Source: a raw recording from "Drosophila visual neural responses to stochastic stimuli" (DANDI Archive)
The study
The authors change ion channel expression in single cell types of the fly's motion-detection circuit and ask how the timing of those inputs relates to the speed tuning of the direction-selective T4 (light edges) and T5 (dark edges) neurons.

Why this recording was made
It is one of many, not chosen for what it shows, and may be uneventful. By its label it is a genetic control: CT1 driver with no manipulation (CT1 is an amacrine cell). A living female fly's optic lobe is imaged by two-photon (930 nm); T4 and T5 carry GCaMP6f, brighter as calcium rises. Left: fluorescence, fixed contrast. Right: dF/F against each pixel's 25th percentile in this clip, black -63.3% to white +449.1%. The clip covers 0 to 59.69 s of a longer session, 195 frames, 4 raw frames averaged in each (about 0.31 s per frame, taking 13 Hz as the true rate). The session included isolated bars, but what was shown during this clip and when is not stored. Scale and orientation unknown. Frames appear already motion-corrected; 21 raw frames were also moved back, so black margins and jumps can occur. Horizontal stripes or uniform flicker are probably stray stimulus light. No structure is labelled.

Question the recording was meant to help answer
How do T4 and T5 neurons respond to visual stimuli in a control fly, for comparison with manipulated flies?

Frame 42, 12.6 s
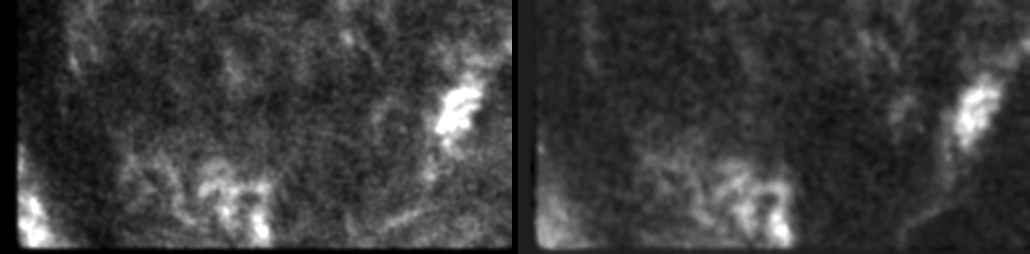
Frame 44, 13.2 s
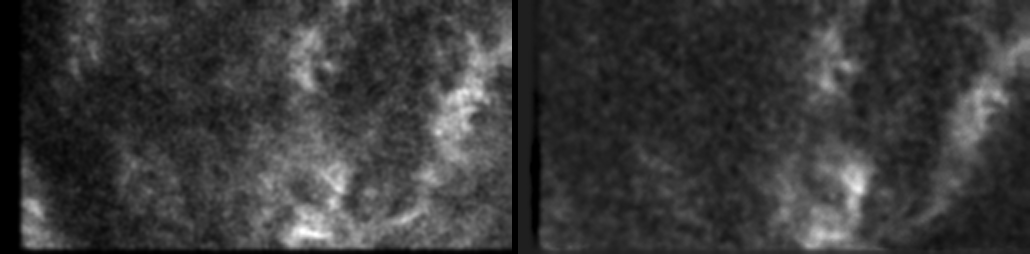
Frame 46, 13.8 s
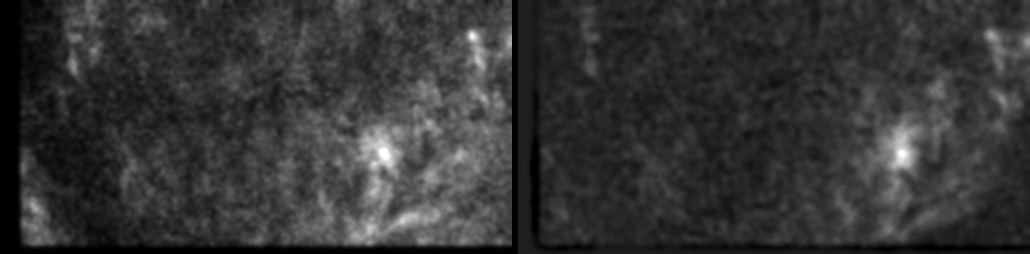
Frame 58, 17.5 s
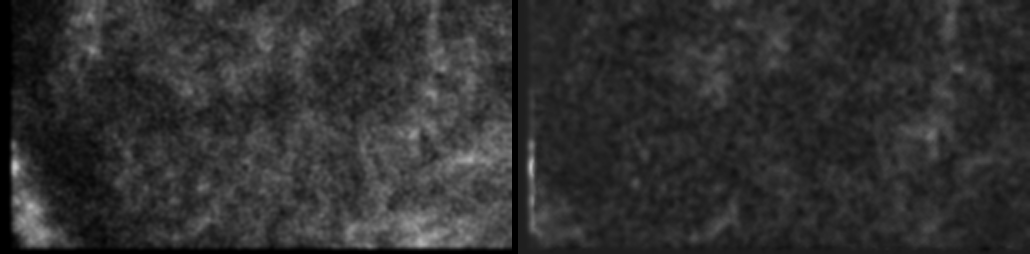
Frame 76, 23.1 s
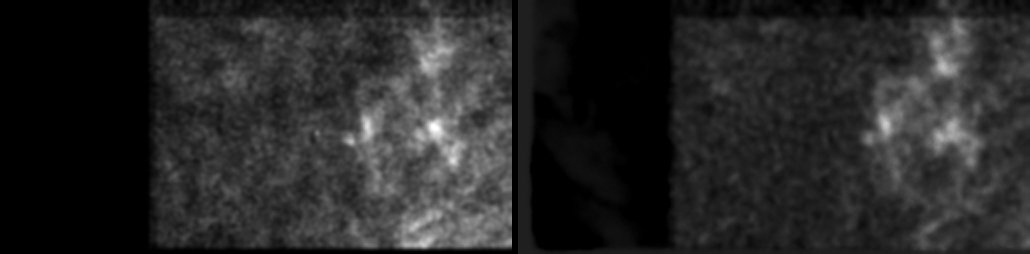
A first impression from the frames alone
Opposite-direction waves recruit largely different strips of T4/T5 neurites. Seen: two waves move away from the dim zone (11.4-14.5 and 24.3-26.5 s), mostly along the clump-side strip. Two move toward it (34.2-36.6 and 46.5-48.9 s), peaking deeper in the mesh. Same-direction waves share sites and opposite ones overlap little, although the compact swelling at 13.8 s lies near the deeper strip. Known: T4/T5 terminals are sorted by preferred direction into four lobula plate layers. Inference: the strips may be layers with opposite tuning, which would give an anatomical direction readout in one plane without a stimulus log.

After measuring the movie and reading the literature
Opposite motion lights neighbouring layers of fly motion neurons
In this fly and in four of five others, a wave of activity sweeping one way across motion-detecting nerve endings mostly lit one thin curved strip, and a wave sweeping back mostly lit the strip beside it, which fits the textbook layered arrangement of these cells although the stimulus record needed to prove it is missing.

What cannot be tested comes first. There is no stimulus log, layer marker or scale, and only two sweeps each way per fly. Direction as the cause is therefore inferred, not shown.

What is seen agrees with the first reader. In this control fly, 4 of 4 waves follow one rule: two travelling away from the dim zone mainly light a curved strip on the clump side, and two travelling back mainly light a parallel strip deeper in the mesh. Peak time by column confirms reversed travel (rho 0.98, 0.97, -0.89, -0.98). Peak maps of same-direction waves correlate (0.64, 0.47) and those of opposite waves do not (-0.08 to 0.12). The offset is 23-30 pixels. Strips defined on one pair of waves predict the other pair in both splits. Separation is incomplete: toward waves leave 51-69% as much signal in the away strip.

Several measurements went the other way. Averaging over fixed time windows loses the effect, with same-direction maps the best match in 0 of 6 flies. Because peak maps might favour noise or brief events, I then averaged three frames following the wave; this gave the same strips in 5 of 6 flies, and temporal variation in 6 of 6. Those two tests were chosen after the failure. The fly rec_15983400 fails the wave-following test and shows no clean reversal. Column offsets in rec_15982325 are mixed, and repeatability in rec_15982840 is not significant (P 0.086). The count I keep is four of five other movies.

Processing is an unlikely source. Averaging four raw frames blurs each wave over about 0.3 s but cannot move activity sideways between strips. The clip's excerpting limits the number of waves and hides the stimulus. Motion correction left at most 2.1 pixels of shift in these sweeps; in rec_15982840 movement is too poorly measured to exclude. The black margin removes the start of the second away wave.

The best explanation is adjacent lobula plate layers of T4/T5 terminals tuned to opposite directions and swept in retinotopic order, at about 0.87. A difference of stimulus position or edge polarity remains possible.

This is known. The nearest paper opened, PMC8769539, maps it with the same indicator and moving edges in 14 flies; PMC5047565 images the sublayers and PMC5582866 states the layer rule. Nothing is left as new. The source paper could not be opened, and its abstract does not mention layers.

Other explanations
1. Different screen position of the two stimuli rather than direction: about 0.05. For: no log. Against: both sweeps cross the same columns in reverse order, the offset lies across the band, and it recurs in other flies. Not excluded.
2. Light v dark edges (T4 v T5) rather than direction: about 0.04. For: polarity unknown. Against: T4 and T5 of one preferred direction share a layer.
3. Dendrites v terminals, or another neuropil, in one strip: about 0.02. For: no marker. Against: strips are adjacent and parallel.
4. Tissue movement: about 0.01 here. Largest shift 2.1 px against 23-30 px. Not excluded in other6.
5. Spontaneous waves: below 0.01; times coincide across six flies.

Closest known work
Nearest: PMC8769539 (opened in passages). GCaMP6f in T4/T5 lobula plate terminals with moving ON/OFF edges; layer A tuned on average front-to-back, layer B back-to-front, abrupt changes at subtype boundaries; 3537 units in 14 flies. Same phenomenon; this clip has four unlogged sweeps and adds nothing new.
PMC5047565 (opened in passages): GCaMP5 in T4/T5 terminals; the four cardinal directions activate specific sublayers, mapped in the imaging plane. Differs: gratings of known direction.
PMC5582866 (opened in passages): states the four layers and their directions, citing Maisak et al. 2013 (not opened).
PMC10522332 (opened in passages): ROI selection only; no layer map in the passages read.

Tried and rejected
Fixed-window time averages lose the effect: same-direction maps are the best pairing in 0 of 6 flies and both hold-out splits pass in 3 of 6. Replaced by a wave-following mean and temporal s.d. after seeing that failure, so the choice was not made in advance. Fixed A2 window and supra-threshold time-x correlation, spoilt by the black margin and old activity; replaced in checks. Slower events at about 14-22 and 36-46 s and the top strip were not analysed.

